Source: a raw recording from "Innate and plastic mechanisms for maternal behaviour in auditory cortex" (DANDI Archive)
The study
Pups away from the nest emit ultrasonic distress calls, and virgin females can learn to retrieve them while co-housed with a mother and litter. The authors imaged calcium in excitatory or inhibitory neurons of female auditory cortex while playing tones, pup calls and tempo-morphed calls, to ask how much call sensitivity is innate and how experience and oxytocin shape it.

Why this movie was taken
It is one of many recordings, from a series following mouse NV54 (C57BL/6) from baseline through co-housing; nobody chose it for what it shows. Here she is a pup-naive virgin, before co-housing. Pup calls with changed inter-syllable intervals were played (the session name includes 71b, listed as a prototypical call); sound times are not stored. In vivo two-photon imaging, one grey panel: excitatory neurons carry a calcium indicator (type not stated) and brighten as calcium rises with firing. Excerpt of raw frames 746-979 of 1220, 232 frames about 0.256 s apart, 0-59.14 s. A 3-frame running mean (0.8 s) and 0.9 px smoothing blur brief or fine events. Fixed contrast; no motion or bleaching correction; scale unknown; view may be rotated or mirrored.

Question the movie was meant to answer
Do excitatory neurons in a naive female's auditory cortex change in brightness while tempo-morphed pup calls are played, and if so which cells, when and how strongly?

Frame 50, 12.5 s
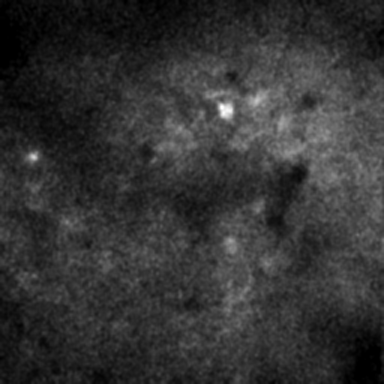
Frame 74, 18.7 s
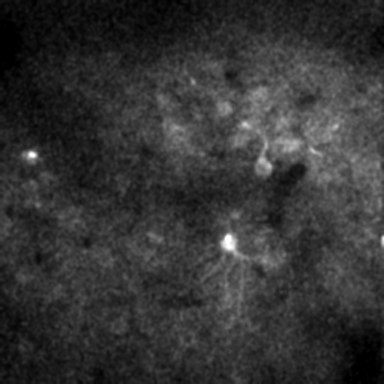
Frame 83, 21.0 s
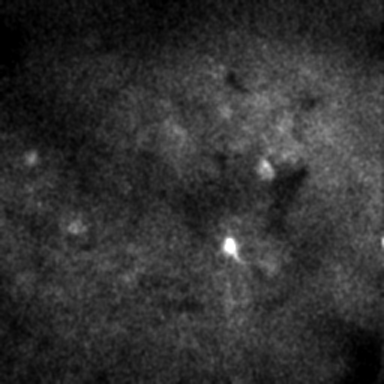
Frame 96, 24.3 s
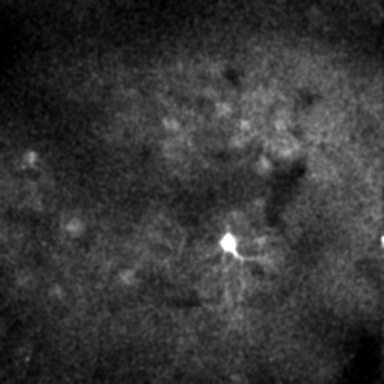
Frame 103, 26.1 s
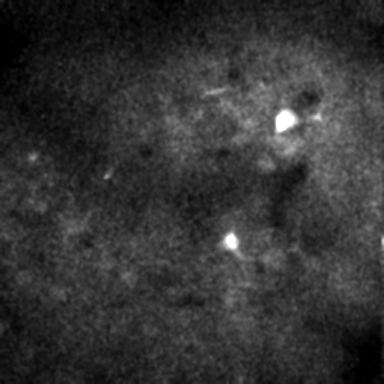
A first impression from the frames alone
Edge soma follows all three strong events of the lower cell, lies on its scan rows, and may slightly lead once. Seen: the edge soma rises with the lower cell near 6.7, 18.4 and 23.6 s (earlier notes give r = 0.83, and r = 0.87 in another baseline recording). The two stay at almost the same height whenever both are lit, so a horizontal scan or detector echo needs a stricter test. Two things argue against a simple scaled echo: the edge signal is already clear at 6.7 s while the lower soma is only moderate, and it is still visible near 30 s when the lower soma is dim. The saturated far-side and upper cells make no obvious copy, though for the upper cell an equal offset would fall outside the field. Inference: a stable co-active pair in a naive female, through shared input, a connection or the same call preference. A slight lead by the edge soma would make it less likely to be simply driven by the lower cell.

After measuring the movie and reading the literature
Twin edge cell is a scan-return ghost
The "second neuron" at the picture's edge that flashes together with a neuron in the middle is almost certainly the same neuron imaged twice, because the last one or two columns show a diagonal cut through the whole field instead of the neighbouring tissue.

Two needed tests could not be run: raw unsmoothed frames and the authors' Methods were unavailable. The mechanism below is therefore inferred, while the duplication itself is measured.

The first reader saw a neuron in the lower middle of the field brighten together with a partial 'soma' on the opposite edge, and proposed a co-active pair. The co-variation is real: r = 0.94, 0.77-0.92 with clipped pixels excluded, and 7 of 7 clear events in three recordings of this mouse.

But the edge spot is almost certainly not a second neuron. It occupies the last one or two raw columns, which do not show the tissue beside them in 6 of 6 movies. When the tissue moved 7 px left between sessions, a real soma should have come into view; it stayed a sliver.

The last column instead shows a diagonal cut through the field. With the lower cell's rows excluded, the best line runs from x about 30 at the top to about 348 at the bottom in 6 of 6 movies from three mice. Its joint score, 0.776, exceeds the largest of 300 rotated controls, 0.401. The line chosen in the other two mice alone predicts NV54's last column at r = 0.75-0.91, and at the lower cell's height lands at x = 229, on that cell. Temporal fluctuations choose the same line. This explains why the upper cell, at almost the same x but far from the line at its height, leaves no copy.

Other active spots on the line are also copied, but not all: 14 of 32 exceed the off-line 95th percentile, with 0 of 10 in rec_15981147. Those ten are dim. All 6 of 6 spots with strong signal are copied, a cut chosen afterwards. One off-line spot reached r = 0.60.

The likely cause (inference) is that displayed columns are scan lines and the last was recorded while the slow mirror returned at this 3.9 Hz frame rate. It would then sample the cell about 0.10 s later in the same frame. That predicts a small false lead, seen in 3 of 3 NV54 movies. The measured lags fit only roughly, with one outlier. Averaging and excerpting could not produce the copy, though smoothing widens it.

The link therefore says nothing about shared input, connectivity or call preference. For these six recordings, the last two raw columns should be cropped before pair correlations are computed, because a bright cell on that diagonal can gain a false partner. Whether the authors already did so is unknown.

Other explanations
Real edge neuron co-active through shared input, a connection or call preference: about 2%. For: E/L ratio varies and raw frames were not seen. Against: the line fitted in other mice lands on the lower cell, other on-line cells are copied, no widening after the 7 px shift, foreign last column. 
Fixed horizontal-offset echo, or fast-axis flyback from a fixed x: under 1%. The upper cell at (110,224), nearly the same x and bright for long periods in rec_15981096, leaves no copy (edge change -2.5); the diagonal lies at x about 121 there. In the main movie the upper cell's rows did change by +7.0 +/- 1.6 and in rec_15981100 by +2.3 +/- 0.6, against source changes of 96 and 125, too small for a copy. 
Wrap-around from the left edge: under 1%; no synchronous spot at the left edge and the profile matches only at the bottom rows. 
Detector echo: under 1%; other saturated cells make no copy on their rows. 
Chance: rejected, 7 of 7 events in three recordings. 
Display processing: the 3-frame mean, smoothing, clipping and excerpting cannot move a cell 155 px; smoothing and enlargement do spread the foreign raw line(s) over about 4 display columns, and the running mean blurs lags.

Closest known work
PMC8387235 (the only paper opened, passages only): follow-up co-housing work citing the source paper. Same: the setting. Differs: no scan ghost or cell pair in the passages found. PMC11147734 (not opened, abstract): resonant-scanner jitter; same class of mirror-motion error, but jitter and not a duplicated cell. PMC8354639 (not opened, abstract): estimating signal and noise correlations from two-photon data; the analysis a real pair would need. No paper on this exact ghost was found. That galvanometer retrace lines hold scrambled content and are normally cropped is general knowledge, not a paper opened here. Nothing biological is left as new; only a warning specific to these files remains.

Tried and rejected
Fixed-x flyback and same-row copying failed because the upper cell at the same x is not copied. Non-negative fits using one fixed mixture of columns for all rows explained the lower-cell rows only. A first curved-path search was invalid because it could match the last column to itself; redone with x limited to 362 and the neighbour regressed out. E/L ratio against sideways motion gave opposite signs in two movies (-0.61, +0.61) and the main-movie shift search hit its limits; not used. A check returned nothing and was rerun as a check. Not possible here: unsmoothed, unclipped raw frames, shifting the field, and reading the authors' Methods.

